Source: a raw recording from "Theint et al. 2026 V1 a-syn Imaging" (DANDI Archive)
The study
Lewy body dementias involve alpha-synuclein aggregates in cortical neurons and impaired visual perception. The authors injected primary visual cortex (V1) of Thy1-jRGECO1a mice with alpha-synuclein pre-formed fibrils, which seed aggregates, or a control solution, and imaged the awake mice through a cranial window over the following months.

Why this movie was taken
It is one of many recordings of spontaneous and visually evoked activity, not chosen for what it shows. Mouse 641, awake and head-fixed before a black screen, 1 month after injection; the file does not say which injection it got. Two-photon imaging of upper-layer V1. The red calcium indicator jRGECO1a brightens in neurons and their processes when they fire; it does not report aggregates. Left: fluorescence, fixed contrast. Right: same field, dF/F above each pixel's 30th percentile in this clip, black 0% to white +80%; its faint flickering grain is photon noise. Pixel 1.1 µm. 150 frames, 0 to 59.6 s, about 0.4 s apart, each averaging four raw frames (10 per second); an excerpt of a 3000-frame recording. Frames were rigidly aligned (largest shift 11 raw pixels); motion in depth remains and can mimic brightness changes. No stimulus is recorded.

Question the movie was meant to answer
Which neurons or processes, if any, are active without visual stimulation, when, and how strongly?

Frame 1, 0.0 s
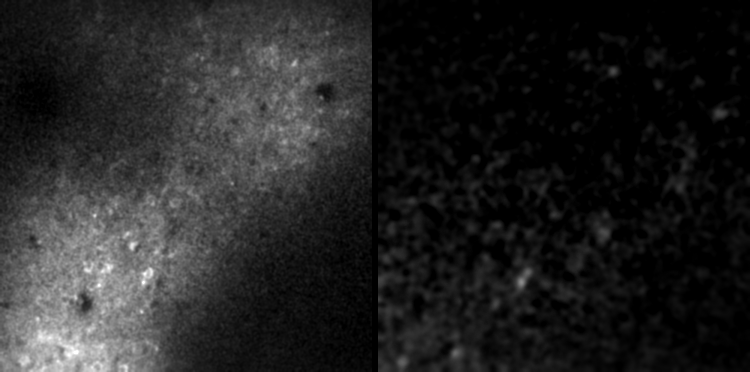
This is upper-layer primary visual cortex in an awake mouse, where pyramidal neurons sit in a dense felt of dendrites and axons, the neuropil. The Thy1 promoter drives jRGECO1a mainly in excitatory neurons. When a cell fires, voltage-gated channels admit calcium and the indicator brightens within tens of milliseconds; in the published Thy1 lines it then halves in only about 0.11-0.18 s [PMC6181368]. Each 0.4 s frame therefore blurs single spikes, and a signal lasting several frames implies continued firing. In other work, V1 stays active without visual input, driven by recurrent connections, thalamic input and arousal. Seeded alpha-synuclein has raised spontaneous activity and synchrony in somatosensory cortex [PMC8643497], but this mouse's injection is unknown, so the clip can only describe its spontaneous activity.

At the start the network is mostly quiet. Several cell bodies appear as rings because the indicator carries a nuclear export signal, and small dark gaps in the neuropil are probably blood vessels. The dark flanks give too little signal to judge activity. Only a few spots rise modestly: the clearest, about +40%, coincides with two ring-like cells on the lower flank, separate from the ring-like pair just above the lower vessel. These could be weak or decaying calcium transients, but one frame cannot separate them from a small change in depth.

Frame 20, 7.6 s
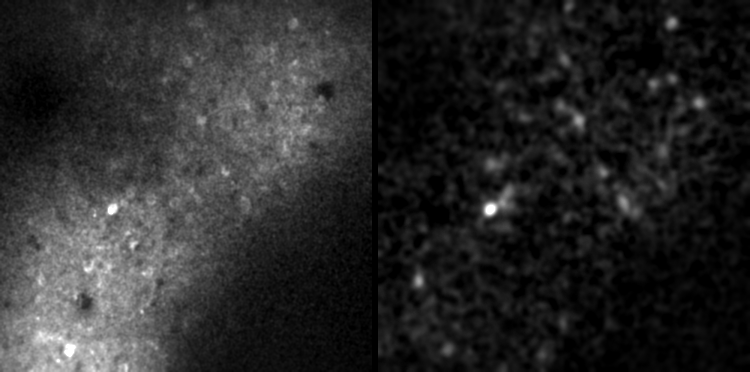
Individual neurons fire briefly, with one weak shared rise. At 0.4 s a cell beyond the upper vessel nearly doubles its signal and is down to +24% by 0.8 s. At 1.6 s three sites, near the ring-like pair and toward the waist, reach +60-75% while the neuropil lifts about 10% across the strip. All but the weak lift's traces are gone by 2.0 s, as expected of a small volley shared by a few cells. A bright neuron near the lower edge rises to +60% at 3.2 s and decays in place over 0.8 s.

At 7.6 s one neuron between the ring-like pair and the waist is the strongest so far. It was already at about +55% at 7.2 s and now reaches about +105%, with a fainter elongated patch, perhaps a process, next to it. The ring-like pair, the bright cells nearby and the lower vessel keep their place and shape, so a large change in depth is unlikely, and a burst admitting calcium into one cell fits best. Several fainter somata around the upper vessel and waist also appear at about +45%; some of these could be in view through a small shift, so they cannot be called synchronous firing.

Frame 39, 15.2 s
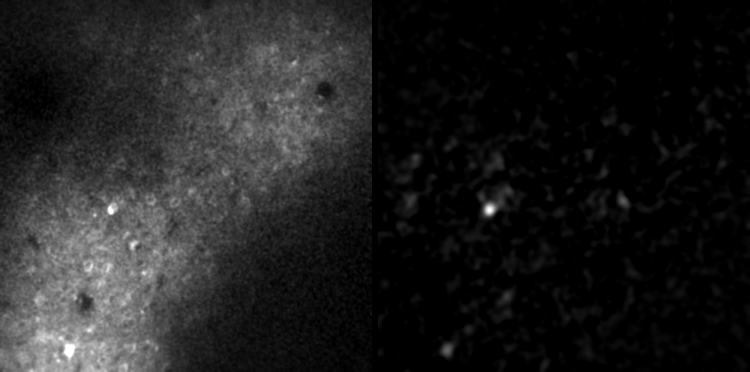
Activity stays sparse: single neurons fire one after another while the neuropil stays near baseline. The strong neuron of 7.6 s decays in place, to about +40% at 8.0 s and near baseline at 8.4 s, with its surroundings still in focus, so it was very probably a calcium transient.

Two cells in the upper tissue rise briefly at 9.2 s. A cell above the upper vessel then holds about +75-85% for two frames, 12.0 and 12.4 s, and one at the far side of the lower tissue, away from the flank, peaks at 13.2 s. The clearest event is a single soma at the waist: near baseline at 13.2 s, about +130% at 13.6 s, +100% at 14.0 s and back by 14.4 s, while neighbouring rings keep their shape. A brief burst spread over about a second fits, followed by clearance, and its isolation argues against a population event.

At 15.2 s the neuron of 7.6 s rises again by about 80%, in the same place. The filled cell near the lower edge is only modestly up and the rings remain in view, so repeated firing is more likely than a return to another depth.

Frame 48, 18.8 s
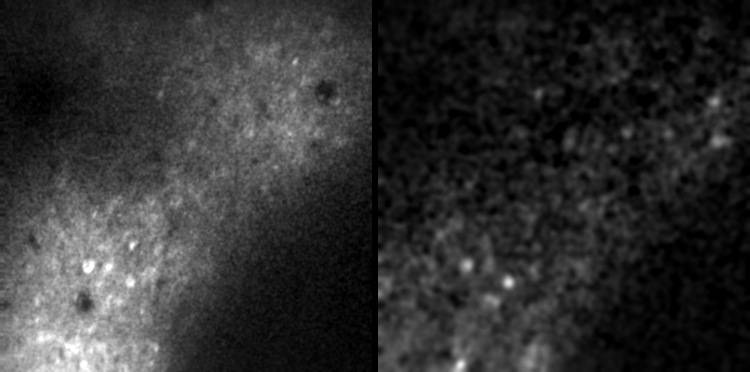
The network goes from near silence to a broader, still modest rise. The neuron of 15.2 s decays through about +54% at 15.6 s and is gone by 16.0 s; almost nothing is active until a far-side cell rises at 17.2 s. At 17.6 s one soma at the waist reaches about +120% while neighbouring rings stay defined, and it is down to a third of that by 18.0 s. That fits another brief burst, but in a different cell, about 35 µm from the one that fired at 13.6 s.

The neuropil is at or below baseline at 18.0 s, then climbs within two frames to about +18% in the lower tissue at 18.8 s, with the upper tissue lagging at about +6%. One member of the ring-like pair reaches about +50%, and a cell near the lower vessel more. Pooled calcium entry into many dendrites and axons could produce this. Running is an uncertain explanation, because in darkness most V1 excitatory neurons barely respond to locomotion [PMC5030095]. Fine structure also softens abruptly at 18.4 s, so brain movement accompanies the rise and co-activation remains unproven.

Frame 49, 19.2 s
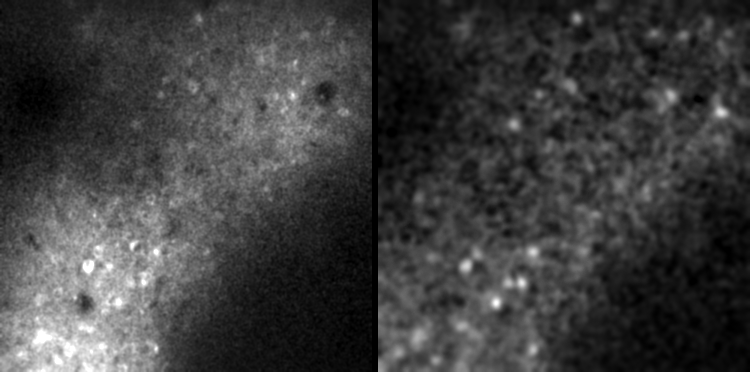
Activity now spreads along the whole strip of visible tissue, the broadest rise so far. Within one 0.4 s frame the neuropil goes from about +18% to +25% in the lower tissue and from +6% to +16% in the upper, and about a dozen soma-sized spots stand out. They include a cluster on the flank side of the lower vessel, and separate cells near the upper vessel and along the upper edge. One member of the ring-like pair stays raised, at about +60%, and keeps its place, whereas the strong spot at the lower edge has faded, so the active set is partly changing.

Near-synchronous calcium entry into scattered neurons and their shared dendrites and axons would fit, probably driven by recurrent input or an arousal change; in other work V1 neuropil fluctuates coherently over at least 200 µm [PMC5519560]. The fine structure is still not that of the quiet plane, so depth or motion contributes, and the dark vessel gaps brighten too, which means that some of the rise is light from outside the focal plane. The pair member that stays raised in place is the best evidence for real co-activation.

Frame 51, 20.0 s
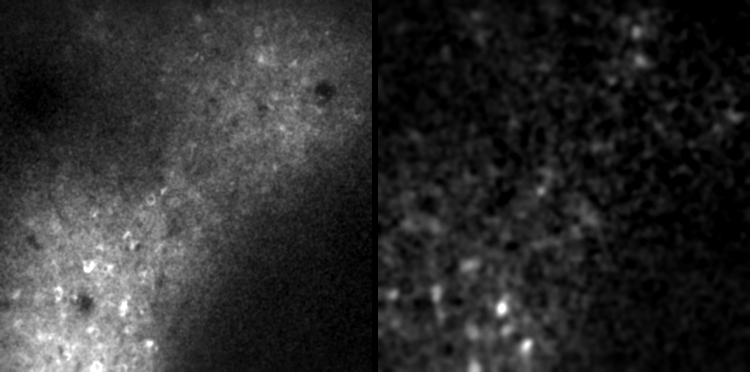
The broad rise collapses, leaving V1 with scattered local signals. The neuropil peaks at about +30% in the lower tissue at 19.6 s, then by 20.0 s halves there and falls to about +4% around the upper vessel. Calcium clearance can do this: with a half-decay below 0.2 s in the Thy1 lines, the indicator itself permits a fall of several-fold in 0.4 s, so the speed does not argue for a change in depth.

The bright somata are a separate matter, because most are replaced rather than fading together. Cells beside the upper vessel give way to others nearby at 19.6 s, when a short process and its bright spot also appear at the strip's waist. By 20.0 s, rings and a filled cell not evident at 19.2 s have come into view around the lower vessel, and the filled cell is among the strongest signals. Different cells moving into focus probably explain many of these spots, which weakens the case for co-activation of the somata. One member of the ring-like pair does keep its place and stays at about +45% throughout, so sustained firing in that cell is likely.

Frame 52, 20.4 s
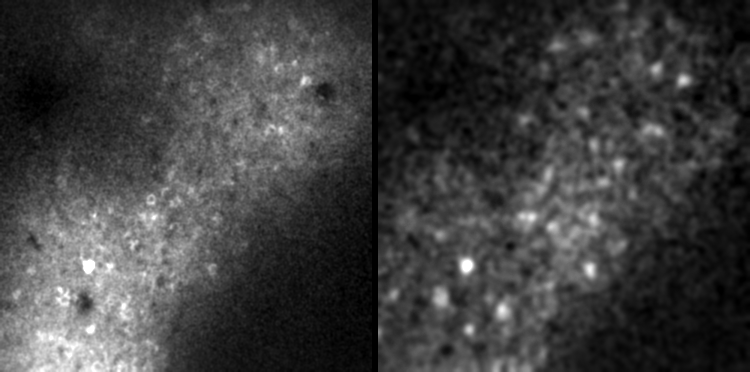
The broad rise returns within a single 0.4 s frame, so V1 again shows raised neuropil, about +25% in the lower tissue and +17% in the upper, with about a dozen soma-sized spots from the lower vessel through the waist to the upper vessel. Pooled calcium entry into dendrites and axons could cause this, as a second volley about a second after the first. The indicator is fast enough for a dip and rebound in 0.8 s, so two volleys are as plausible as a brief excursion in depth.

The strongest candidate for real firing is the brighter member of the ring-like pair, just above the lower vessel. It has been raised in place since 18.8 s, and its ring now fills in and reaches the ceiling. A burst fits, although a section through its cap would also hide the dark nucleus. A cell beside the lower vessel is raised while still a ring, and two or three somata along the flank and near the upper vessel pass +50%. One ring at the waist keeps its shape and rises only modestly, so nearby spots are not all explained by a uniform shift. Yet filled cells near the lower edge fade, so changing focus still contributes.

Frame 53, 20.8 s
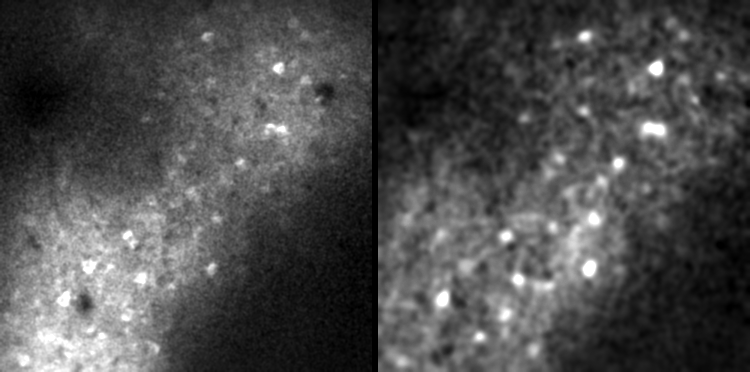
The network reaches its strongest state so far: neuropil climbs to about +34% in the lower tissue and +25% in the upper, and about a dozen somata sit near the ceiling. Several already raised at 20.4 s, including the pair below the upper vessel, a cell above it and cells down the lower flank, strengthen in place, one flank soma to about +150%. Continued spiking would fit, because calcium from successive spikes adds up before it clears, and recurrent or arousal-related drive could sustain it.

The depth has probably shifted too, since fine structure now departs most from the quiet plane. The ring at the waist almost disappears, and a ring-like cell beside the lower vessel is replaced by a compact, filled one, as if somata were now cut near their caps. The lower vessel and the brighter member of the ring-like pair hold their places, however, and that neuron stays at about +60%, so it probably keeps firing. The neuropil rise is real population activity only in part: vessel gaps and dark flanks rise by 16-23%, less than the tissue, which suggests scattered or out-of-plane light in the signal, while movement may have changed its amount.

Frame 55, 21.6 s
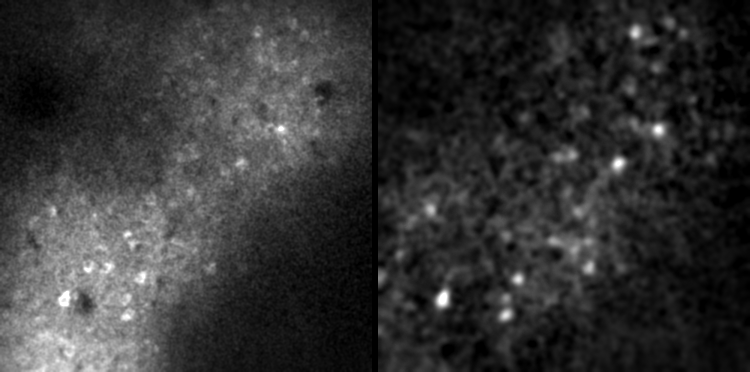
The broad activation is winding down. The neuropil weakens at 21.2 s, to about +27% in the lower tissue, and at 21.6 s is still +10-16% along the strip, so the fall is steep but not complete. A cell on the lower flank dims stepwise in place, from about +155% to +110% to +65%. A fast indicator would lose its signal within a frame once spiking stopped, so this slow decline suggests firing that tapers. The brighter member of the ring-like pair stays near +64% at 21.2 s, then drops to about +17% while still in view as a ring, which fits its firing ending. Rings are sharpening again, but the waist ring is still faint, so the tissue is probably only part of the way back to its usual depth.

The neuron beside the lower vessel stays at the ceiling throughout, as a filled profile. It was already raised while still a ring at 20.4 s, which favours real firing, although its filled look coincides with the shifted depth and may partly reflect a cap section. A cell at the waist and one of the pair below the upper vessel, both near +90%, also outlast the neuropil, so spiking probably persists in these individual cells.

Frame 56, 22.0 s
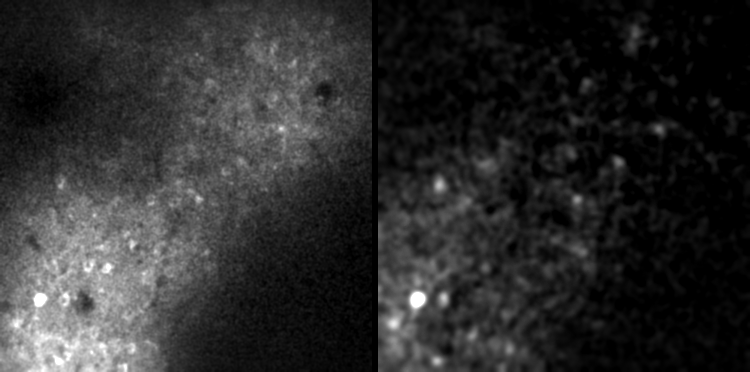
The broad activation has ended in the upper tissue and waist, where neuropil is near baseline, but it lingers at about +18% in the lower tissue. The cells that outlasted it are decaying in place, to about +40% at the waist and below the upper vessel. Falling calcium after firing stops explains these. The waist ring is visible again, so the tissue is returning to its usual depth, and cells that vanish below the lower vessel while others appear along the lower edge may reflect that.

The strongest signal is now a different neuron. A round soma just beyond the vessel-side neuron goes from baseline at 21.6 s to the ceiling within one frame. A burst is plausible, since a faint disc lay in this place at 8.0 s, although the returning depth could have helped to bring it into view. The vessel-side neuron falls from the ceiling to about +50% and shows a ring again. It is still well above baseline in that plane, as it was as a ring at 20.4 s, so it probably did fire, with the depth shift exaggerating its filled look. One of the ring-like pair stays weakly raised, so those cells show little sign of renewed firing.

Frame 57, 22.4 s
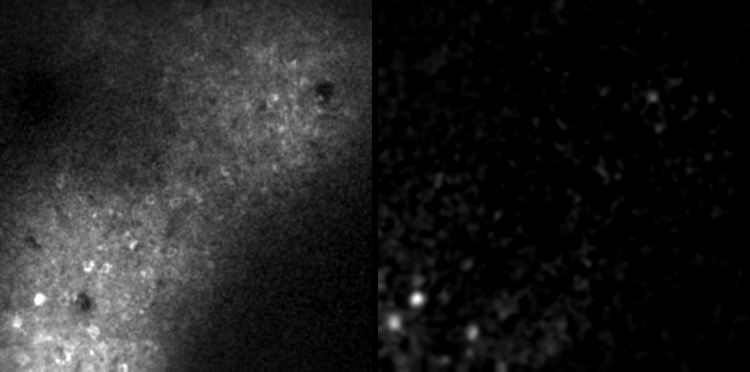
V1 is back to near silence: the neuropil rise left in the lower tissue drops from about +18% to +3%, and only three soma-sized signals stand out, all around or below the lower vessel. Calcium clearing from dendrites and axons after the broad activation fits, and a drop within 0.4 s is what a half-decay below 0.2 s predicts.

The round neuron persists in place at about +73%, only slightly smaller and dimmer. A signal held over two frames in a fast indicator suggests that it fired in both, or that calcium is still high after a strong burst. The vessel-side neuron has meanwhile fallen to about +11% and its ring has almost merged with the tissue, which decaying calcium explains, although some depth change remains possible because a ring-like cell below the vessel is modestly raised and rings near the upper vessel sharpen. The cell near the lower edge fades from about +70% to +56%, so it may hold residual calcium or still be firing. One of the ring-like pair dims and neither rises, giving no sign of renewed activity there.

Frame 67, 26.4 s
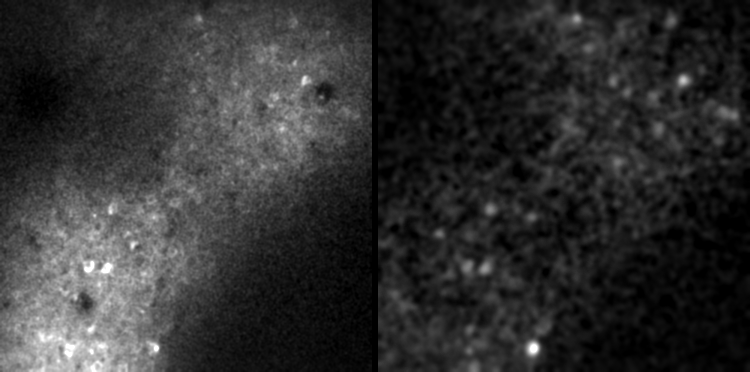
V1 passes through its quietest spell, then single neurons fire one after another before a weak, broader rise. The round neuron beside the lower vessel decays in place through about +28% at 22.8 s and is gone by 23.2 s, completing a transient. By 23.6 s field brightness is about 10% below baseline and only traces of signal remain, around the waist.

At 24.4 s a cell near the upper vessel, already visible as a ring, rises from +12% to about +90%, then falls through +60% to near baseline by 25.2 s in the same place. A burst followed by clearance fits. Neuropil lifts around the upper vessel at 24.8 s, about +11%, while the lower tissue stays below baseline and landmarks hold. That confinement favours real local input over a field-wide brightness change.

At 26.0 s three separate neurons peak together: the near-waist neuron of 7.6 and 15.2 s, a cell below the upper vessel, and one of the ring-like pair at about +60%, whose partner follows at 26.4 s. A cell near the lower edge then reaches about +95%, and neuropil lifts by about 12% everywhere. Shared drive to a few cells is plausible.

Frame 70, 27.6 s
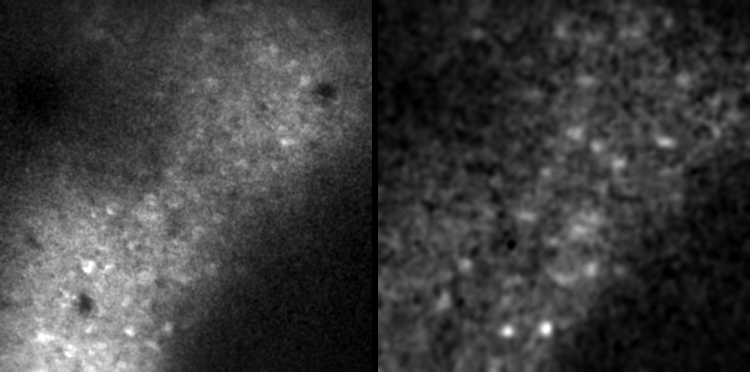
V1 ends its weak rise, stays sparse, then enters a new broad rise that is probably part activity and part motion. The neuropil is near +5% at 26.8 s, yet the ring-like pair, the near-waist neuron and the lower-edge cell stay raised. All four then decline in steps over 0.8-1.2 s, the lower-edge cell from about +95% to +75% to +35%, and are low by 27.2 s while still in view. Tapering firing and calcium clearance fit, so their earlier rise was probably real spiking. A cell near the upper edge goes from weak to about +70% and back in place between 26.4 and 27.2 s, suggesting a brief burst.

At 27.6 s the neuropil lifts by about 20% along the whole strip, the largest rise since 21 s, and two neurons near the lower edge reach or approach the ceiling; one was already raised. Arousal or recurrent input could drive this, but the bright landmark cell above the ring-like pair drops below baseline and the waist ring swells and blurs. The depth has clearly changed, so co-activation remains unproven.

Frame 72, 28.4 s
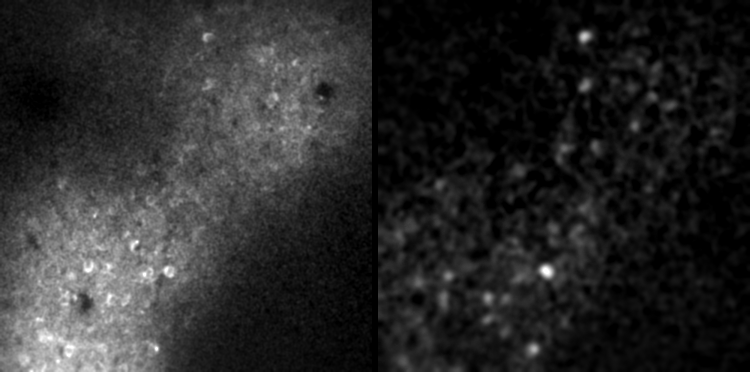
V1 leaves its broad rise and falls back to sparse activity. The neuropil drops first around the upper vessel, to about +7% at 28.0 s, while the lower tissue is still at +17% and its flank holds a cluster of raised somata; by 28.4 s it is at +10% or less along the strip. Calcium clearance would fit, but the bright landmark cell above the ring-like pair returns to view and the waist ring regains its size. This supports the earlier suspicion that the 27.6 s rise was partly an excursion in depth. The two neurons near the lower edge dim in place over both steps, so residual calcium after firing is possible there.

Against this fall, a neuron on the lower flank, beyond the lower vessel, climbs over two frames from about +30% through +54% to the ceiling as a bright, well-defined ring, and one near the upper edge rises to about +60%, with a weaker rise in its neighbour. Many rings sharpen at the same time yet stay only slightly raised, so brief bursts in these cells are plausible. Better focus may still exaggerate their brightness.

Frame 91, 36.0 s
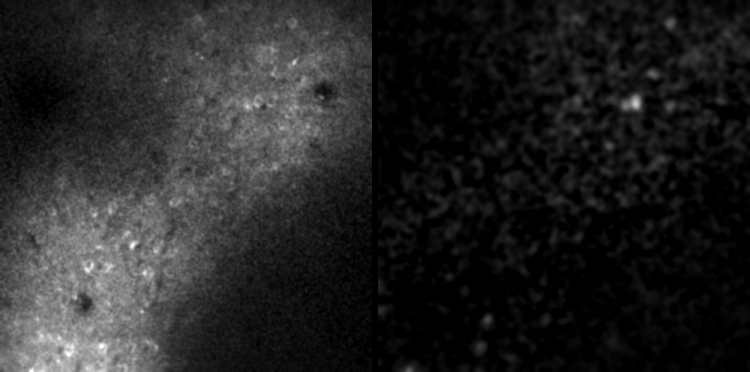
V1 shows sparse activity with one weak shared rise and one neuron that fires repeatedly. The lower-flank neuron falls from the ceiling at 28.4 s to about +23% by 28.8 s, as a burst should. A bright cell near the lower edge peaks at 29.2 s. At 30.0 s neuropil lifts by 10-14% along the strip with half a dozen somata at +50-75%, a smaller version of the earlier broad rises, and little is left by 30.8 s.

The cell near the upper edge and its neighbour peak together at 31.6-32.0 s, with weaker spots beside the upper vessel. The upper-edge cell then falls to about +30%, rises again to about +60% at 32.8 s, drops, and reaches +85% at 33.6 s, while the neighbour stays near +40%. That divergence favours a series of separate bursts in one cell over a change of depth shared by both.

At 34.8 s two distant neurons fire: one beyond the upper vessel, the same cell that rose at 0.4 s, and one at the near side of the waist. Several lower rings remain visible without rising. By 36.0 s both have faded and two adjacent spots near the upper vessel are the main signal, perhaps firing or newly in focus.

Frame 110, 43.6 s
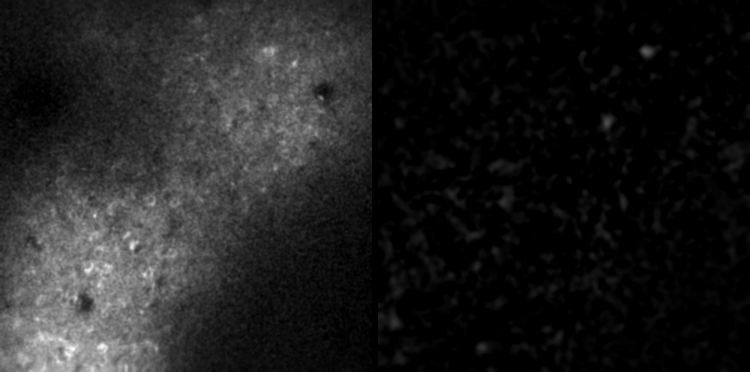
V1 stays sparse: single neurons fire in turn, the neuropil stays within about 10% of baseline, and by 43.6 s the network is almost silent. The bright neuron near the lower edge rises to about +50% at 37.2 s, holds near the ceiling at 37.6-38.0 s and falls to +18% at 38.4 s. The neuropil is slightly below baseline at 37.6 s and the neighbouring cells and ring-like pair keep their shape. It peaks again at 41.2 s. Repeated firing on top of a high resting signal is therefore more likely than changing focus.

Two adjacent lower-flank neurons rise at 38.4-38.8 s, to about +55% and +70%; they are near each other and overlap in time, so they may share input. A ring beside the lower vessel jumps to about +60% at 40.0 s and decays within a frame. The strongest event is an isolated neuron at the far side of the lower tissue, about +80% at 40.4 s and +95% at 40.8 s with almost nothing else active, then gone. The same cell rose at 13.2 s. The ring-like pair stays in view without a clear rise. A ring near the upper edge at 42.4 s is the repeatedly active cell of 31.6-33.6 s, probably firing again.

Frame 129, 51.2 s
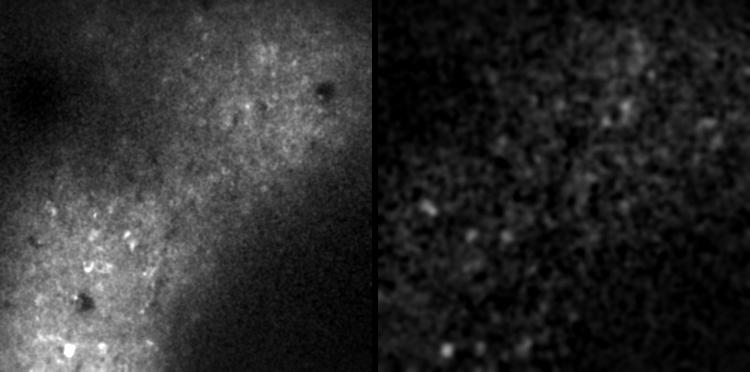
V1 stays sparse, and its main event is three separate neurons firing together at 47.6 s. Earlier, a cell between the upper edge and the upper vessel rises by about 50% at 44.4-45.2 s and is back at baseline by 46.0 s, while one beyond the upper vessel peaks sharply at 44.4 s and a cell beside the lower vessel rises modestly at 46.0-46.4 s. These staggered rises fit separate brief bursts.

At 47.2 s the neuropil lifts slightly, about +8% in the upper tissue and +4% in the lower, too little to tell from the field's usual flicker. At 47.6 s the brighter member of the ring-like pair fills and reaches the ceiling, a waist soma rises to about +90%, having begun at 47.2 s, and a cell at the lower edge passes +60%. The pair member is still at about +62% at 48.0 s and near baseline at 48.4 s, a filled ring becoming an open ring in the same place while landmarks stay put. This is among the clearest calcium transients so far, and the partner does not share it.

By 51.2 s a diffuse rise of under 10% returns with scattered spots. The waist ring is fainter then, so a small depth shift may contribute.

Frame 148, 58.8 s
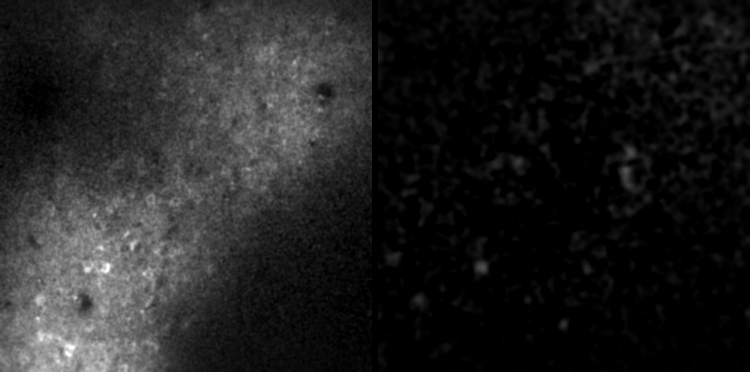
V1 stays sparse, apart from one rise confined mainly to the lower tissue, and ends near baseline. The far-side neuron of 40.8 s fires again at 51.6 s. A cluster near the lower edge and flank follows at 52.0 s, one cell at the ceiling, and two waist somata peak in turn at 52.4 and 53.6-54.0 s, so staggered bursts remain plausible.

At 54.8 s the bright lower-edge neuron and a cell lying between the ring-like pair reach about +78%, and the near-waist neuron rises too. At 55.2 s neuropil reaches about +18% in the lower tissue but only +6% in the upper. The round neuron on the vessel's outer side, a faint disc until then, fills to the ceiling at 55.2 s, falls to about +27% at 55.6 s and is a faint disc again by 56.4 s. It did the same at 22.0 s, so a repeated burst is much likelier than a constantly filled cell drifting into focus. The pair and vessel keep their place, and the regional limit argues against a field-wide change, although rings near the upper vessel suggest a small shift.

By 56.4 s almost nothing is raised while many rings remain visible, so the quiet is not just lost focus. A faint rise at 57.6 s fades, and at 58.8 s one of the ring-like pair brightens weakly.

